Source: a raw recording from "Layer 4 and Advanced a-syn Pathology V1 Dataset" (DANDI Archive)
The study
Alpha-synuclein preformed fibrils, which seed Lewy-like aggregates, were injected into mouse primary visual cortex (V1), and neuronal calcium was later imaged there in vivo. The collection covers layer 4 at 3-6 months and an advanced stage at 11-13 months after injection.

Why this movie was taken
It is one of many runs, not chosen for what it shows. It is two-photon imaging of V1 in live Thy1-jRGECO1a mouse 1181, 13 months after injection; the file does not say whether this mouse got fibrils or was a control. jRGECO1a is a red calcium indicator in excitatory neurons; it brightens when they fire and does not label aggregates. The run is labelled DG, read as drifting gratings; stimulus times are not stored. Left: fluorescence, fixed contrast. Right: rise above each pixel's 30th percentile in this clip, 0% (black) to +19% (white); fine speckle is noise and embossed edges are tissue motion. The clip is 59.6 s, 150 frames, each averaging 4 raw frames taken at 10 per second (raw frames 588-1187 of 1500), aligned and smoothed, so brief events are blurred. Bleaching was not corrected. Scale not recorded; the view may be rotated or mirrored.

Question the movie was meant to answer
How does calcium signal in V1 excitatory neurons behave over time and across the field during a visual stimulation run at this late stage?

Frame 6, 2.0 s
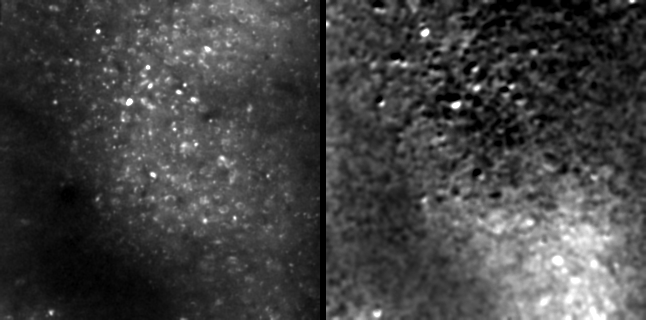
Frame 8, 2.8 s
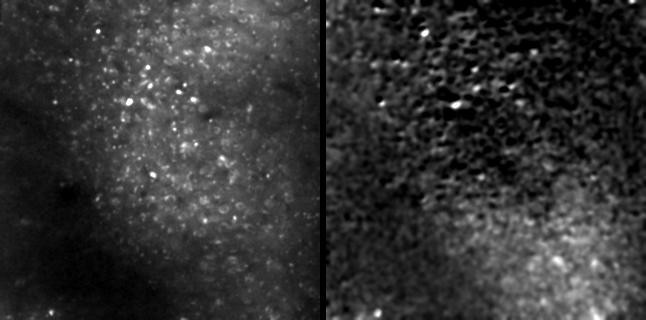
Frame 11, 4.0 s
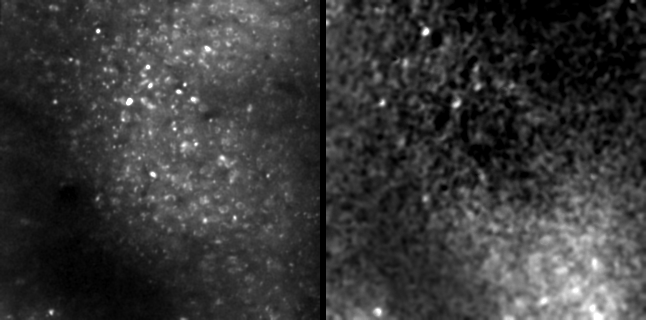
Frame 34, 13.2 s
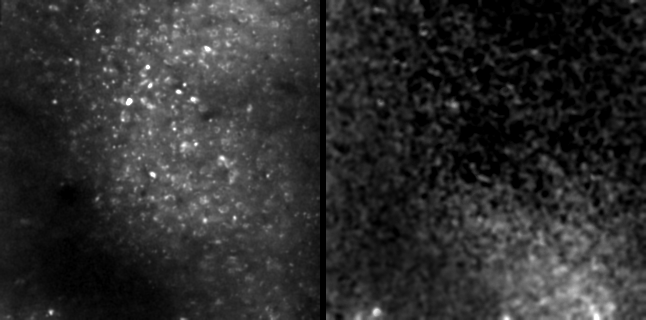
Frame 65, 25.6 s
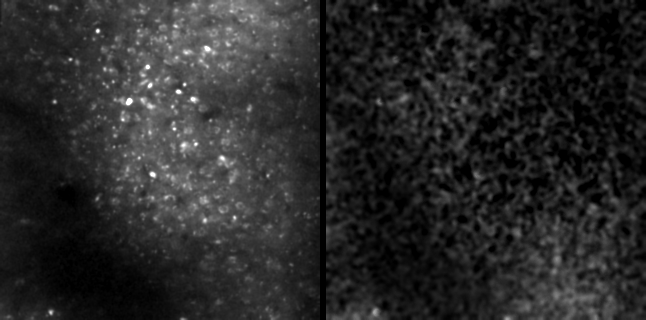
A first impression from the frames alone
Neuropil surges hold a 4 s lattice for almost the whole minute. Seen: noted peaks at 2.0, 5.6-6.0, 10.0, 14.0, 18.0, 22.0, 26.0, 30.0, 33.6-34.0, 38.0, 42.0, 49.6, 54.0 and 57.2-57.6 s lie close to 2 s plus multiples of 4 s. The kymograph shows them as stripes along the whole sampled line at once. Arithmetic: the clip starts at raw frame 588 (58.8 s into the run), so the peaks fall about 0.8 s after multiples of 4 s of run time. Inference: a grating cycle that began with the run would give a plausible jRGECO1a response delay, but stimulus times are not stored, so the phase could be coincidence. Shared synaptic input to axons and dendrites would fit. Stimulus light, stimulus-linked blood volume or a slow arousal rhythm could also pace it. According to the earlier comparison, the rhythm was absent in a spontaneous run and in another grating run of the same mouse, which leaves it unexplained.

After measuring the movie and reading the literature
Visual cortex brightens every four seconds
The diffuse calcium signal of a mouse visual cortex rises about every 4 seconds for a minute, and three of four other grating runs show a related beat at a similar run time while one is opposite, so an ordinary response to a repeating screen stimulus is likely but untested.

The tests that would settle the cause, a stimulus log and a calcium-independent or laser-off control, cannot be run, and one that could be run came out against a simple account: across all four other grating runs, run-time phase does not agree with this movie better than chance (p=0.11).

The rhythm itself is real. Whole-field fluorescence has its largest line at 0.250 Hz with a harmonic at 0.500 Hz. The period is 4.00 s, a 4 s fold explains 46% of variance against a surrogate limit of 13%, and 15 cycles are locked at 0.83. Peaks fall within 0.4 s of the proposed times in 12 of 15 cycles; an extra surge near 28 s fits the 2 s harmonic. It is strongest in the lower bright zone and dim tissue and weak in the bright upper right. Amplitude halves over the minute, compatible with adaptation, bleaching or drift. Motion does not explain it. Averaging and smoothing cannot create a 4 s line, and the equally processed spontaneous clip has none.

Other runs point to a stimulus clock, imperfectly. Mice 1159 and 1235 have a 4 s line within about 0.4 s of this run phase. The other run of this mouse, said to lack the rhythm, has a 2 s beat matching the 2 s harmonic here (0.73 against 0.77 s) but no locked 4 s part. Mouse 1161 is in opposite phase (r=-0.90), unexplained. The spontaneous run has no clear line; the search would find the main waveform there at full size in 10 of 10 placements, at half size in 6.

Neuronal origin is inferred. Uniform screen light fits poorly: modulation varies about fivefold across this field and from 13 units to 0.3 across mouse 1235. Yet here amplitude does not follow brightness (r=-0.16), and dark pixels carry 1.19 against 1.42 in their surround, so some additive light is possible. Blood volume could shape the undershoot.

The signal is diffuse. None of 333 bright spots, net of surround, passes the 4 s test, against 191 of 333 neuropil rings. A 2% response on every trial would have shown in 325 spots; a 4% response on one trial in four in only 47. Strong every-trial spot responses are excluded; tuned cells are not.

Strong neuropil responses to gratings in mouse V1 are published (PMC5519560), as are grating responses of Thy1-jRGECO1a cells (PMC6181368). No source paper was found. Only the setting is new. The likely reading, a recovered stimulus schedule, is ordinary and says nothing about synuclein, since injection status is not recorded.

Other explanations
1) Screen light reaching the detector, about 10% as main cause. For: stimulus-locked, and absolute amplitude in the main movie is independent of brightness. Against: uniform light should add evenly, yet in-phase amplitude runs from 0.7 to 3.7 units across blocks (5th-95th percentile) and from 13 units at the left edge to 0.3 near the right in mouse 1235; dark vessel-like pixels in 1159 carry 0.30 against 0.76 in their surround, though as a percentage these differ less (0.49 against 0.67), and in the main movie dark pixels carry 1.19 against 1.42, which leaves room for some additive or scattered light. The pulse with undershoot is unlike a luminance plateau, but a brief flash at onset would fit. Monitor light gated to line turnaround could make edge gradients; not excluded. 2) Endogenous slow rhythm or arousal, about 8%: disfavoured by the stable 4.00 s period and 4 s lines in three other mice; the failed joint phase test and mouse 1161 keep it open. 3) Stimulus-locked blood volume, about 3%: a volume rise should lower fluorescence with a lag; may shape the undershoot. No blood signal was available to test. 4) Motion or focus, about 1%. 5) Averaging, smoothing or excerpting, below 1%: see rejected list.

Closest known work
Nearest: PMC5519560 (passages opened). Drifting gratings drive strong neuropil calcium responses in mouse V1 layer 2/3, more reliable than somata and correlated over at least 200 um. Same phenomenon; differs in indicator (OGB, GCaMP6s), young mice, 0.5-0.6 s gratings with 1.5 s gaps. What is left as new is only the setting: jRGECO1a, 13 months into a fibril study. PMC6181368 (passages opened): Thy1-jRGECO1a mice, V1 cell responses to gratings and widefield retinotopy from Fourier phase at the stimulus frequency; neuropil treated as contamination. PMC11002944 (passages opened): visual stimulation gives transient widefield calcium activation at onset and offset, a possible parallel to the 2 s harmonic; GCaMP6s, LED blinks. PMC6448874 (passages opened): monitor shuttered during scan lines to avoid stimulus light leak, the main rival. PMC8643497 (passages opened): cortical alpha-synuclein model with two-photon imaging; no gratings in the passages returned.

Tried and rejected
Averaging or excerpting as the cause: averaging 4 frames and 1-2-1 smoothing cannot make a 4 s line (inference), and the spontaneous clip, processed the same way with the same length, has none; excerpting gives exactly 15 cycles, which sharpens the line, but the tapered period search still gives 4.00 s. Joint phase match across all four other grating runs: tested and not significant, p=0.11. Individually, the shift ranks are 2, 7, 7 and 38 of 40. In clip time, the alternative alignment, 1159 and 1161 correlate positively (0.81, 0.61) and 553 and 1235 negatively (-0.14, -0.43), so neither clock fits all runs. Claim that the other grating run of this mouse lacks any rhythm: corrected, a 2 s beat is present. First motion script failed and was redone. The main movie's dark spot was dropped as a light-leak control because it sits near the display floor.

